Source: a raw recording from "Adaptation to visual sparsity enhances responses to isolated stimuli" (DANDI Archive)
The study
The authors image genetically targeted neurons of the motion-vision pathways in the optic lobe of living, head-fixed flies by two-photon microscopy while the fly views light and dark patterns. They ask whether responses depend on contrast changes being rare and isolated or dense.

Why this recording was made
It is one of many, covering ON- and OFF-pathway cell types. Here Tm2 neurons, OFF-pathway medulla cells, express GCaMP6f (brighter = more calcium; R28D05AD, R82F12DBD split driver) in a female aged 2-7 days. One optical plane. Top: fluorescence. Bottom: difference from each pixel's median in this clip (grey none, white brighter, black dimmer). The clip is one minute, starting 2.8 min into a 15 min recording; 195 frames, each averaging 4 raw frames, about 0.31 s apart at the stated 13 frames/s (the file also carries a conflicting rate of 3). Background subtracted, smoothed, fixed contrast. Stimulus type and times are not recorded; scale is not recorded; the picture may be rotated or mirrored. Paired black and white edges may be tissue motion, faint stripes stray stimulus light, and speckle photon noise.

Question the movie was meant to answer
Does calcium in Tm2 neurons change during visual stimulation, and if so where, when and in which direction?

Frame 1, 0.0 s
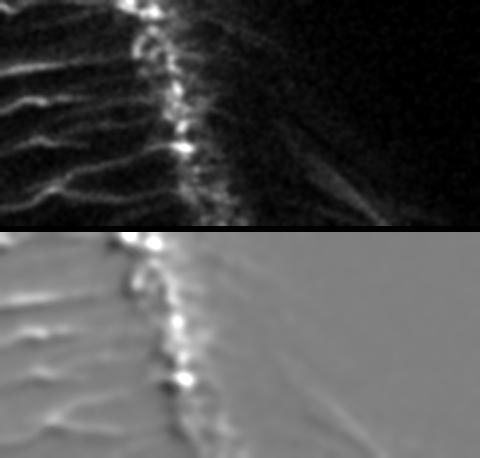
Tm2 neurons are columnar OFF-pathway cells of the fly optic lobe. Each takes input mainly from the lamina neuron L2 in the distal medulla [PMC4496578], crosses the medulla, usually branching in specific strata as Tm cells do, and runs through the second optic chiasm to the lobula [PMC6797552], where it supplies T5 cells, the first direction-selective neurons for moving dark edges. In other work Tm2 calcium rises to dark bars and falls to bright ones [PMC8371135]. GCaMP6f reports that calcium, and the experiment asks whether the response depends on contrast changes being rare or dense.

Here roughly parallel columnar neurites meet a narrow band of bright, beaded varicosities, and further processes run obliquely beyond it. Lobula terminals of Tm2 end just past Lo1 [PMC6338461], so fluorescent fibres on both sides fit better with arbors in the proximal medulla, probably layer M9, with axons leaving for the chiasm. Separate swellings should represent neighbouring points of visual space.

GCaMP is bright in several varicosities and in the neurites entering them, above the clip median. Dark flanks show that the tissue is displaced as well, so one frame cannot establish a visual response.

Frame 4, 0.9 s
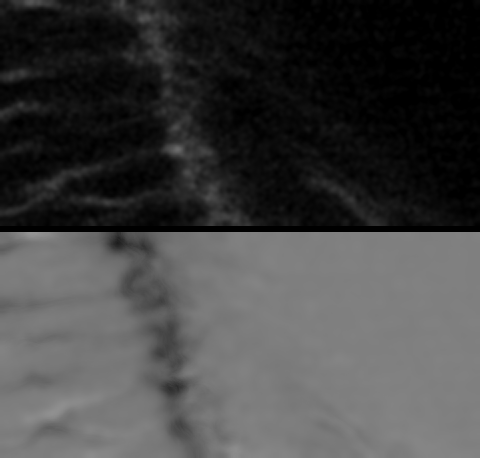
Tm2 calcium probably falls here, column by column along the proximal arbor layer. The loop-shaped varicosities near one end drop below their clip median by 0.3 s, while the middle of the band stays bright and the opposite end brightens further. By 0.6 s the whole band is dimmer, and by 0.9 s every part, the far end included, lies at about 0.4 to 0.6 of its median. Because neighbouring swellings represent neighbouring points of visual space, this order would fit a pattern edge crossing the fly's view, with brightening repolarizing successive Tm2 cells, or darkening responses decaying in turn. Calcium-channel closure, calcium clearance and GCaMP6f unbinding can produce a fall within a few hundred milliseconds.

The columnar neurites dim too, as parts of the same cells should. The tissue shifts and tilts slightly, so part of the loss may be optical. Summed across the width of the band, however, the fall remains more than twofold in most of the layer, which sideways displacement cannot produce. The stimulus remains unknown.

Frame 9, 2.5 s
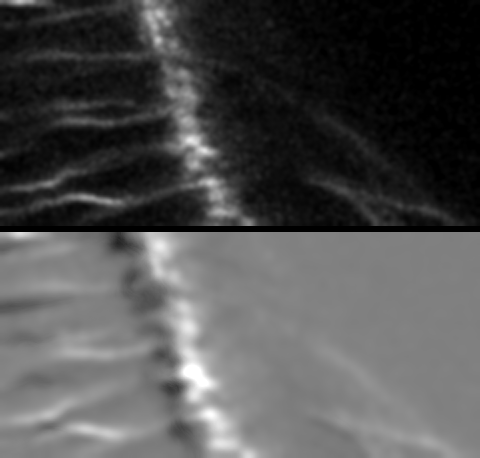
Tm2 calcium probably rises twice in the arbor layer, unevenly across columns, while the tissue moves to a different depth. The band is dim until 1.2 s. By 1.5 s varicosities in its middle and far half brighten while the end near the loop lags; by 1.8 s the far half fades as the lagging end gains. By 2.2 s nearly the whole band is bright, and it stays so at 2.5 s. Opposite changes at the two ends fit columns viewing different parts of a pattern, with local darkening depolarizing Tm2 and opening calcium channels. Global brightness changes alone would not explain this.

The loop is lost and several neurites take other courses, so other arbors are in the plane and comparison with the clip median is unsafe; the shift from 1.5 to 1.8 s is the better calcium candidate. This plane clarifies the anatomy: at 2.5 s a columnar neurite reaches the band and a thin fibre continues obliquely beyond it. That supports proximal medulla arbors, with Tm2 axons carrying on toward the chiasm, rather than lobula terminals.

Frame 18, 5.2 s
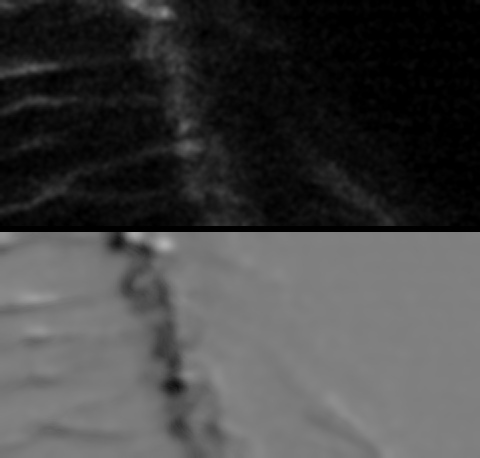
Tm2 calcium probably rises and falls twice more, and both times the columns near the loop lead. The whole arbor layer dims by 3.1 s. At 3.4 s varicosities at the loop end recover while the far edge dims further; by 3.7 s nearly the whole band is bright. The far half then dips at 4.0 s while the loop edge peaks, and the far half peaks again at 4.3 s. Neurites serving the far half brighten with their varicosities at 3.7 and 4.3 s, as expected if depolarization admits calcium through much of each Tm2 cell. A delay of about 0.3 s along the layer fits a contrast change crossing neighbouring receptive fields, though a rocking tilt could imitate one such sequence.

By 4.9 s the layer is down to between half and three quarters of its median, and at 5.2 s to about half, consistent with channel closure and calcium clearance. The tissue is still somewhat displaced, so the depth of this fall is uncertain. Without stimulus times, a visual cause remains a guess.

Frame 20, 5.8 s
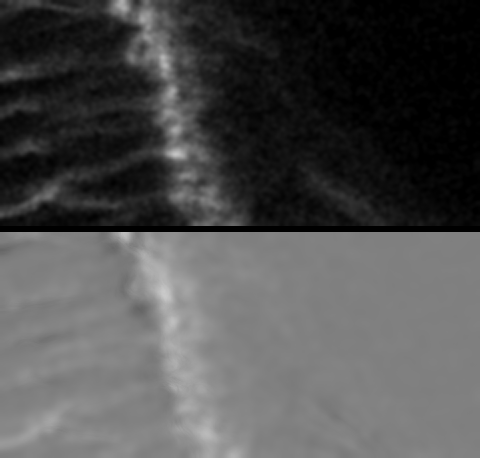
Tm2 calcium probably rises again, as a wave from the loop end to the far end of the arbor layer. From 5.2 to 5.5 s loop-half varicosities gain about threefold within one frame and the straight neurite entering there doubles, while the far edge is still below its median. By 5.8 s the far half reaches its own peak and the loop edge and straight neurite have already faded. The loop keeps its form through the first step, so depolarization opening voltage-gated calcium channels along the cell fits better than sideways movement.

The delay matches the order seen at 3.4 to 4.3 s, again with loop columns first. Each group of neurites follows its own varicosities, which suggests that whole Tm2 cells are being recruited in turn, perhaps as a dark part of the pattern passes from one receptive field to the next. The tissue shifts slightly toward its usual position by 5.8 s, so the size of the second step includes some realignment.

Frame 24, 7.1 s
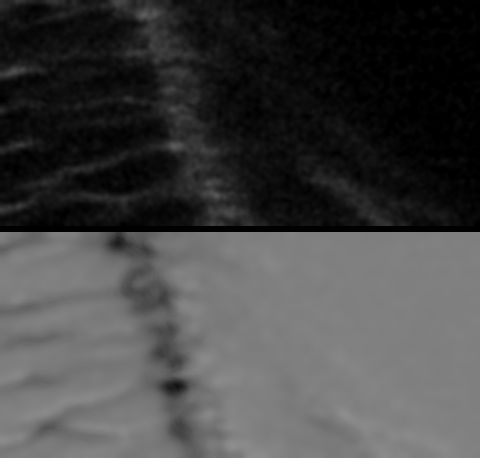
Tm2 columns probably undergo another calcium fall, rise and fall. By 6.2 s varicosities in the middle and far half dim while those near the loop stay close to median. At 6.5 s the middle and far half brighten strongly, together with the bent neurite entering there, as expected if depolarization admits calcium throughout these cells. The tissue is leaving its usual plane, so newly focused arbors may add to the rise.

The fall from 6.5 to 6.8 s is again ordered: the loop half drops to between half and two thirds of its median while the far edge is still slightly raised, and one varicosity at a neurite's entry stays bright until later. By 7.1 s the whole layer is down to about half. Channel closure and calcium clearance could act this fast, and loss of the response at the loop end first is what successive Tm2 columns would show if the same contrast change reached them in turn. Because the varicosities are poorly resolved at 7.1 s, defocus probably deepens the final loss.

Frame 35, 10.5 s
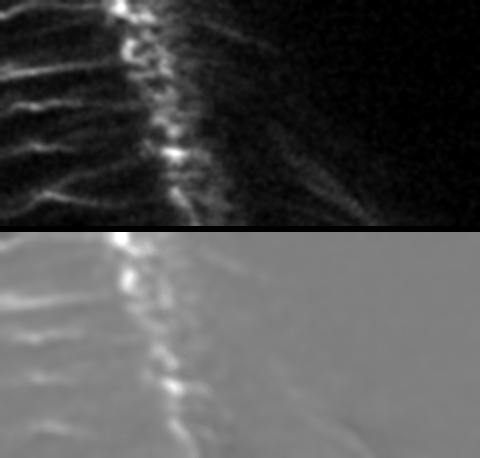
Tm2 calcium probably rises and falls repeatedly, with far columns following loop columns. Arbors and far-half neurites brighten from 7.1 to 7.7 s; the far half peaks at 8.0 s, and all columns dim by 8.3 s. The plane is still displaced up to then.

The tissue returns by 8.6 s, when the loop end and its neurites are bright and the far half is dim. At 8.9 s the far half peaks. By 9.2 s the whole layer is below median, the loop end lowest, and at 9.5 s it reaches a trough near half its usual signal. At 9.8 s the loop half and its neurites surge almost threefold while the far edge stays low; at 10.2 s the far edge peaks, and at 10.5 s the loop half is bright again. The arbors hold almost the same position from 9.5 to 9.8 s, favouring calcium entry over movement. Columns depolarizing one after another, about 0.3 s apart across the layer, fit a changing pattern sweeping their receptive fields, although the stimulus remains unknown.

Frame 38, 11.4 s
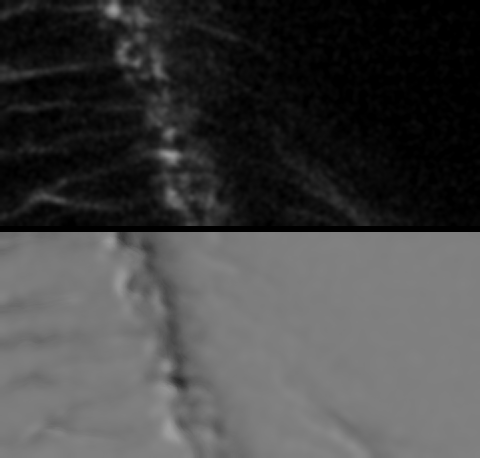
Tm2 calcium probably peaks along the whole arbor layer and then falls, with the loop end leading. By 10.8 s varicosities in both halves, and the columnar neurites feeding them, are bright at about 1.4 to 1.5 times their median, as if most columns in view were depolarized together. By 11.1 s the loop end and its neurites drop below median while far-half varicosities stay raised; by 11.4 s those dim too, leaving the layer between about 0.6 and three quarters of its median. The loop half also led the preceding rise at 9.8 s, so the same columns lead both phases, as expected if a pattern edge or its response passed across neighbouring points of visual space. Closing calcium channels and calcium clearance would produce the fall.

The tissue holds its position between 10.8 and 11.1 s, so movement does not explain the first drop. At 11.4 s the loop is sharply resolved yet much dimmer, which favours a real calcium decrease. The tissue has moved sideways by then, so the dark flank beside the band is mostly displacement. A visual cause remains a guess.

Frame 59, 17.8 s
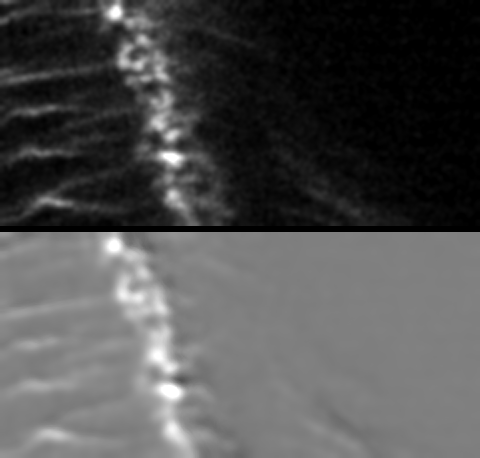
Tm2 calcium probably rises and falls many times in six seconds, usually with the loop half first and the far half about 0.3 s behind. Loop columns peak at 12.3 s and far columns at 12.6 s; all fall to about 0.6 to 0.7 of median by 12.9 s. The loop half surges again at 13.2 s and the far edge at 13.5 s, when the loop edge is already low. After a trough at 14.5 s near half the median, a weaker pair follows at 14.8 and 15.1 s, then a brief middle and far-half rise at 16.0 s.

The strongest step comes from 16.3 to 16.6 s: loop-half varicosities and their straight neurite gain about fourfold within one frame, while the far edge stays below median. The far edge more than doubles by 16.9 s. Everything is dim by 17.2 s, and all columns are bright again at 17.8 s. The arbors keep recognizably the same form throughout. Repeated, ordered recruitment of whole columns fits depolarization spreading with a moving pattern better than tissue movement, though the stimulus remains unknown.

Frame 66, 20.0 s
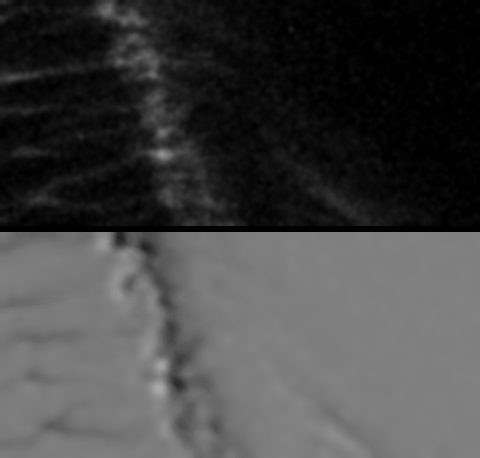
Tm2 calcium probably goes through two more cycles, each starting in the loop half. By 18.5 s varicosities at the loop edge fade to about two thirds of their median while the far edge is still raised. At 18.8 s the pattern is reversed: the loop edge recovers and the far half is dim. By 19.1 s the far half surges and the loop half strengthens, and at 19.4 s nearly all columns and their neurites are bright together. As in earlier cycles, the loop edge therefore recovers about one frame before the far end.

The final fall again starts at the loop end, by 19.7 s, while the far edge stays bright, and spreads to the far end by 20.0 s. Blurring at 19.7 s suggests defocus adds to the first step. At 20.0 s the loop is again partly resolved, yet arbors and most neurites are dim, favouring calcium clearance after channels close. The band has also shifted toward the columnar neurites, so its dark flank is partly displacement. The consistent order supports neighbouring columns seeing the same contrast sequence in turn, but a visual cause remains unproven.

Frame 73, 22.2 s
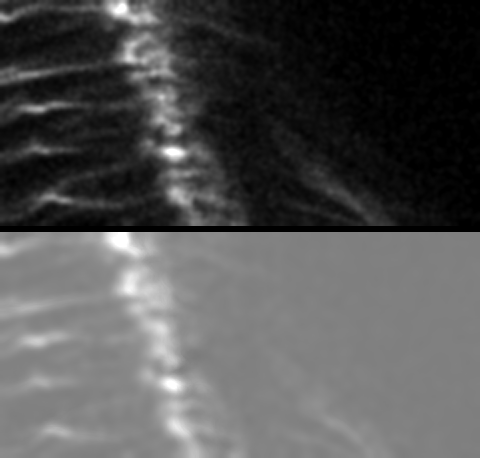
Tm2 calcium probably rises three times. Loop-half varicosities and their neurites brighten by 20.6 s; the loop edge fades by 20.9 s as far-half varicosities and a neurite there gain. The loop half and middle surge again at 21.2 s, with little change at the far end. By 21.5 s the loop half is below median while the far edge stays near it. At 21.8 s the loop half more than doubles, and by 22.2 s almost the whole layer is at 1.5 to 1.7 times its median, with far varicosities still gaining.

The step from 21.5 to 21.8 s is a strong calcium candidate: the loop and brightest far varicosity barely move, yet varicosities and several neurites brighten within one frame, as expected if depolarization opens calcium channels throughout each cell. The oblique axons leaving the layer brighten too by 22.2 s, which would be expected if they belong to Tm2 cells and share their calcium rise, although a small focus change could add something. Far columns again follow loop columns, consistent with a pattern passing across them.

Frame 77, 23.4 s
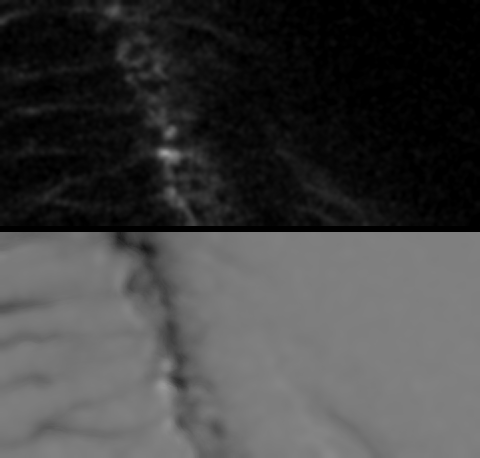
Tm2 calcium probably dips, recovers and then falls steeply, with the loop half leading both declines. Loop-half varicosities and their neurites dim at 22.5 s while the far edge peaks; by 22.8 s the loop half and middle brighten again. At 23.1 s the loop half is already at about half its median, yet far varicosities and the bent neurite on that side remain bright or near median, and these fade only by 23.4 s. Neurites and arbors losing signal together, one group of columns before the other, fits repolarization closing calcium channels throughout each cell, followed by calcium clearance.

The loop remains resolved as a ring at 23.4 s although very dim, so blur alone cannot explain the fall. The tissue holds its position at 23.1 s and has shifted only slightly toward the columnar neurites at 23.4 s. The oblique axons fade with the layer, as other parts of Tm2 cells might. The loop-to-far order is the same in decline as in rise, which a general brightness or focus change would not produce, but its visual origin remains unproven.

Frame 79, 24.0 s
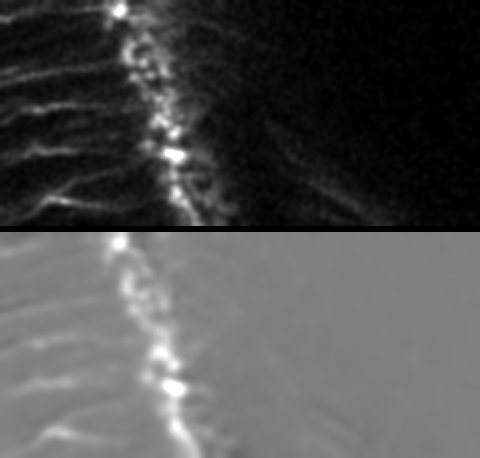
Tm2 calcium probably rises again, first in the columns at the loop end and then along the whole arbor layer. At 23.7 s the varicosity at the layer's loop-side edge more than doubles and nearby neurites gain, while the middle and far half stay at or fall to about 0.4 of their median. By 24.0 s varicosities throughout the band are bright, the far half having gained about fourfold within one frame, and the bent far-half neurite has recovered from almost invisible. Brightening of neurites and arbors together, delayed in the far columns, fits depolarization opening voltage-gated calcium channels in successive groups of cells, perhaps as local darkening reaches them.

The oblique axons are no brighter at 24.0 s than at 23.7 s, so a uniform gain in signal is unlikely; those axons may belong to columns outside the strip in view. The band moves by very little between these two frames, so realignment cannot account for a fourfold change, although the loop is less well resolved at 23.7 s and some refocusing may enlarge the step.

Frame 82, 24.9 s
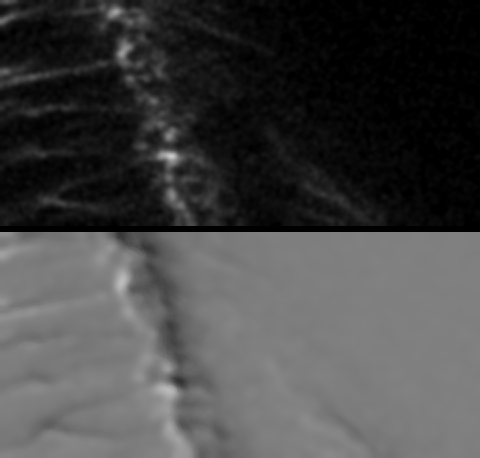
Tm2 calcium probably falls along the whole arbor layer, recovers mainly in the middle and far half, then falls again. By 24.3 s varicosities return to about their median at both ends and the bent far-half neurite fades, although some loop-end neurites stay bright. At 24.6 s the brightest far varicosity and the bent neurite rebound together, while the loop-edge varicosity keeps only part of its earlier signal. By 24.9 s nearly all varicosities are faint.

The rebound is a good calcium candidate: the far varicosity barely moves, and a thin axon beyond the loop end, newly visible at 24.3 s, persists through both dim and bright states. Depolarization of the far columns alone would fit this. Still, a fall and rebound within 0.6 s approach the limit of GCaMP6f decay, so small focus changes may sharpen both. The final drop coincides with a shift toward the columnar neurites, making the dark flank partly displacement.

Here the far half rises without a clear loop-half rise before it, unlike the preceding cycles, so not every contrast change need cross all the columns in view.

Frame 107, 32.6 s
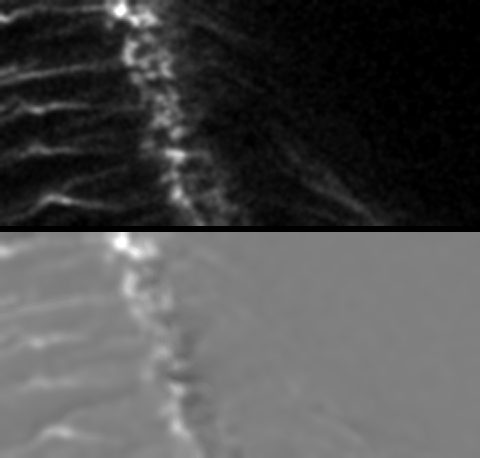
Tm2 calcium probably stops fluctuating here: after several more cycles the whole arbor layer goes quiet for nearly two seconds, then becomes active again. By 26.8 s most columns peak; at 27.4 s two neighbouring far varicosities stand out beside dimmer neighbours, with the neurite into the brighter one, fitting depolarization of one or a few Tm2 cells. Loop columns are still raised at 28.6 s.

From 28.9 to 30.5 s every column falls together and stays low, reaching about 0.3 of its median at 29.8 to 30.2 s, the lowest of the clip so far. Arbors, columnar neurites and oblique axons all decay smoothly, as expected if calcium is cleared while nothing depolarizes the cells, perhaps in a pause between stimuli. The band shifts toward the columnar neurites as the pause begins, but the loop stays resolved, so displacement cannot explain so deep a loss.

Activity returns in all columns at 30.8 s. The far half then peaks at 31.4 s and the loop edge only at 31.7 s, opposite to the earlier order. A visual cause remains unproven.

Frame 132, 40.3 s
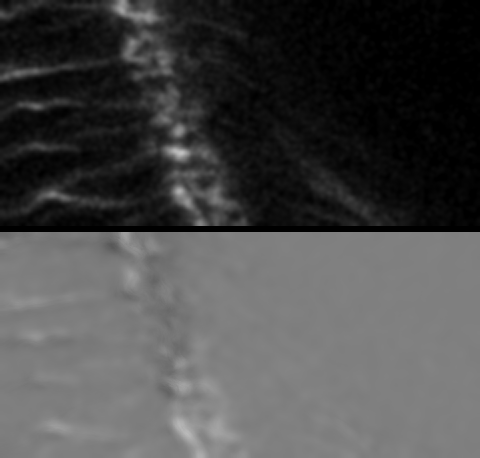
Tm2 columns at the two ends of the arbor layer probably carry the same calcium changes out of step, but now the far end leads. Far varicosities and the bent neurite are bright at 33.8 s while the loop half and straight neurite are low; at 34.2 s this is exactly reversed. The far edge rises again at 34.5 s and the loop half follows by 34.8 and 35.1 s. The clearest pairs are far at 37.8 s then loop at 38.2 s, and far at 38.8 s then loop at 39.1 s. By 40.0 s all columns are below median, and at 40.3 s the far edge is first to rise.

The far end thus leads by about 0.3 s, opposite to the loop-first order seen before the quiet spell near 30 s. The arbors stay resolved throughout and keep nearly the same position. Whole cells, neurite with arbor, taking turns in a reversible order fits a contrast pattern crossing their receptive fields and then crossing them the other way. Overall brightness change cannot explain it, and tissue tilt would have to reverse its timing too. The stimulus remains unrecorded.

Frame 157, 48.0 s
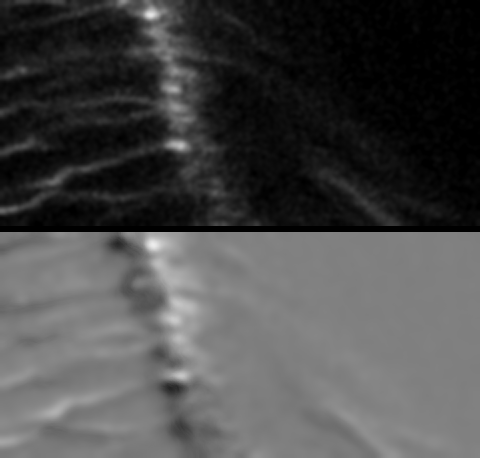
Tm2 calcium probably keeps rising and falling every second or so, with the far half still leading the loop half, until a larger tissue shift obscures the response. Far columns peak at 40.9 s and the loop edge at 41.2 s; the far edge again at 41.8 s and the loop half at 42.2 s; loop columns reach a strong peak at 44.0 s. At 45.2 s the far half drops to about half its median while the loop edge holds, and at 45.5 s the loop edge and straight neurite are low while the far half has recovered to near median. This alternation fits groups of columns depolarizing and repolarizing in turn. Columns in both halves are bright at 46.8 s, but the plane has begun to change, so refocusing may add to calcium entry.

From 47.4 s the match to the usual plane fails, and at 48.0 s the loop is lost, varicosities form a narrower row and several neurites take new courses. Different arbors are in the plane, so these gains and losses say little about calcium. The bent far-half neurite now looks more like two that cross or fork.

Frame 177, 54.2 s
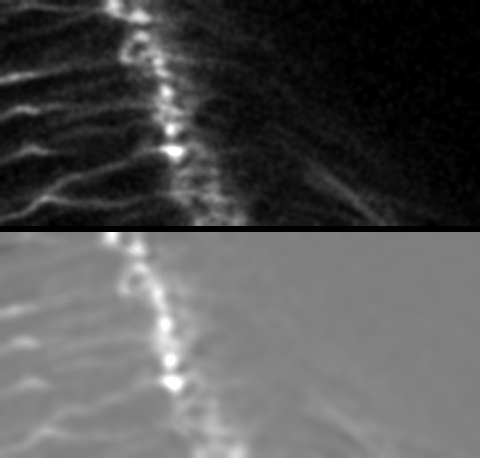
Tm2 calcium probably resumes its far-then-loop alternation once the tissue has returned near its earlier plane. Until 49.2 s the arbor layer is still displaced, so its brightness says little about calcium. From 49.8 s the loop is in place again: the far edge leads and the loop half and middle surge to about 1.65 times their median at 50.2 s. By 50.5 s the far edge has dropped to about two thirds of its median while the loop edge is still raised, and at 50.8 s the far edge is bright and the loop edge low. Most columns are bright from 51.1 to 51.7 s.

At 52.0 s the middle and far half dim while the loop edge stays raised; far columns recover at 52.3 s. Smaller alternations follow, and at 54.2 s the middle, the brightest far varicosity and several neurites rise together. The arbors barely move over these last steps, so calcium entry is the likelier cause. Neurites change with their own columns, as expected if the whole Tm2 cell is depolarized. The order is the same as from 31 to 47 s, supporting a moving pattern, but stimulus times are missing.

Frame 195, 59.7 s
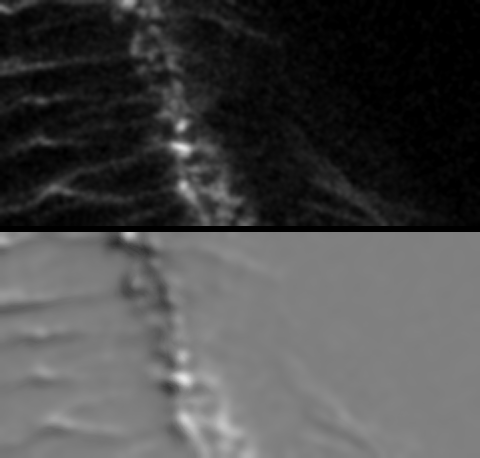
Tm2 calcium probably moves in opposite directions at the two ends of the arbor layer again, ending with a fall in the loop half. The brightest far varicosity peaks at 55.1 s and the loop edge at 55.7 s, when nearly all columns are strongly raised. By 56.0 s the far edge is below median while the loop edge is still bright; at 56.3 s this is reversed, the far edge high and the loop edge low. Far columns peak at 57.2 s and the loop half at 57.5 s. This alternation, far columns first by about 0.3 s, fits neighbouring columns depolarizing and repolarizing in turn as a contrast pattern crosses their receptive fields.

At 59.4 s the far edge dips, and by 59.7 s it is bright again while loop-half varicosities and the straight neurite are faint. The thin axon beyond the loop end persists, favouring calcium clearance over loss of focus, though the layer has shifted a little.

Across the clip Tm2 calcium probably rises and falls repeatedly, loop columns first in the first half and far columns first after the quiet spell near 30 s. Without stimulus times a visual cause remains unproven.

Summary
Tm2 cells carry OFF signals from one point of visual space each. In other work their calcium rises to dark bars and falls to bright ones [PMC8371135], and they drive T5 cells in the lobula. Here parallel columnar neurites meet a beaded layer and fibres continue obliquely beyond it. This is probably the proximal medulla arbor layer, with axons leaving for the chiasm, rather than lobula terminals, which end just past Lo1 [PMC6338461].

GCaMP6f probably reports repeated calcium rises and falls, often two- to fourfold within 0.3 s, as at 16.3-16.6 and 23.7-24.0 s. Neurites change with their arbors. Until about 24 s the loop end leads the far end by about 0.2-0.3 s. From 28.9 to 30.5 s the whole layer is quiet, at about 0.3 of its median at 29.8-30.2 s. From about 31 s the order is reversed, and the far end leads by about 0.3 s to the end of the clip.

The tissue moves and tilts, most at 1-4, 6.5-8 and 47.4-49.2 s, when other arbors enter the plane. The first and last frames match in position, yet the loop half is less than half as bright at 59.7 s while the far edge is brighter.

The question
The movie answers it largely. Tm2 calcium very probably changes in both directions, in arbors and neurites, in most seconds of the clip except the quiet spell. The best rises are at 5.5, 9.8, 16.6, 21.8 and 24.0 s, where structures keep their form; clear falls are at 11.1, 23.1 and 28.9 s. The shared, ordered sequence survives when measured movement is removed, so movement alone is unlikely.

A travelling order that reverses after a pause fits visual drive by a pattern moving one way and then the other. This is inference, because stimulus type and times are missing. The movie cannot show whether rises follow darkening or whether responses depend on sparsity. Stimulus records and receptive-field maps are needed.

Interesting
1. The order of activation along the layer reverses after the pause. A change of motion direction is the simplest guess. Confidence is high for the reversal and moderate for the cause, since two different patterns could also do it. Aligning the traces with the stimulus record would decide.

2. All columns fall together near 30 s and stop fluctuating. This may be the resting level between stimuli, so ongoing stimulation may hold Tm2 calcium above rest. Confidence is moderate, because the tissue also shifts as the pause starts. Repeating known pauses, with a calcium-insensitive red marker, would test it.

3. Columnar neurites brighten and dim with their arbors. Voltage-gated channels may admit calcium along the whole cell, or calcium may spread from arbors. Confidence is high for the shared change and low for the mechanism. Faster imaging with voltage imaging and channel knockdown could separate them. No steady rhythm is established; successive loop-half peaks are 0.6 to 3.4 s apart.

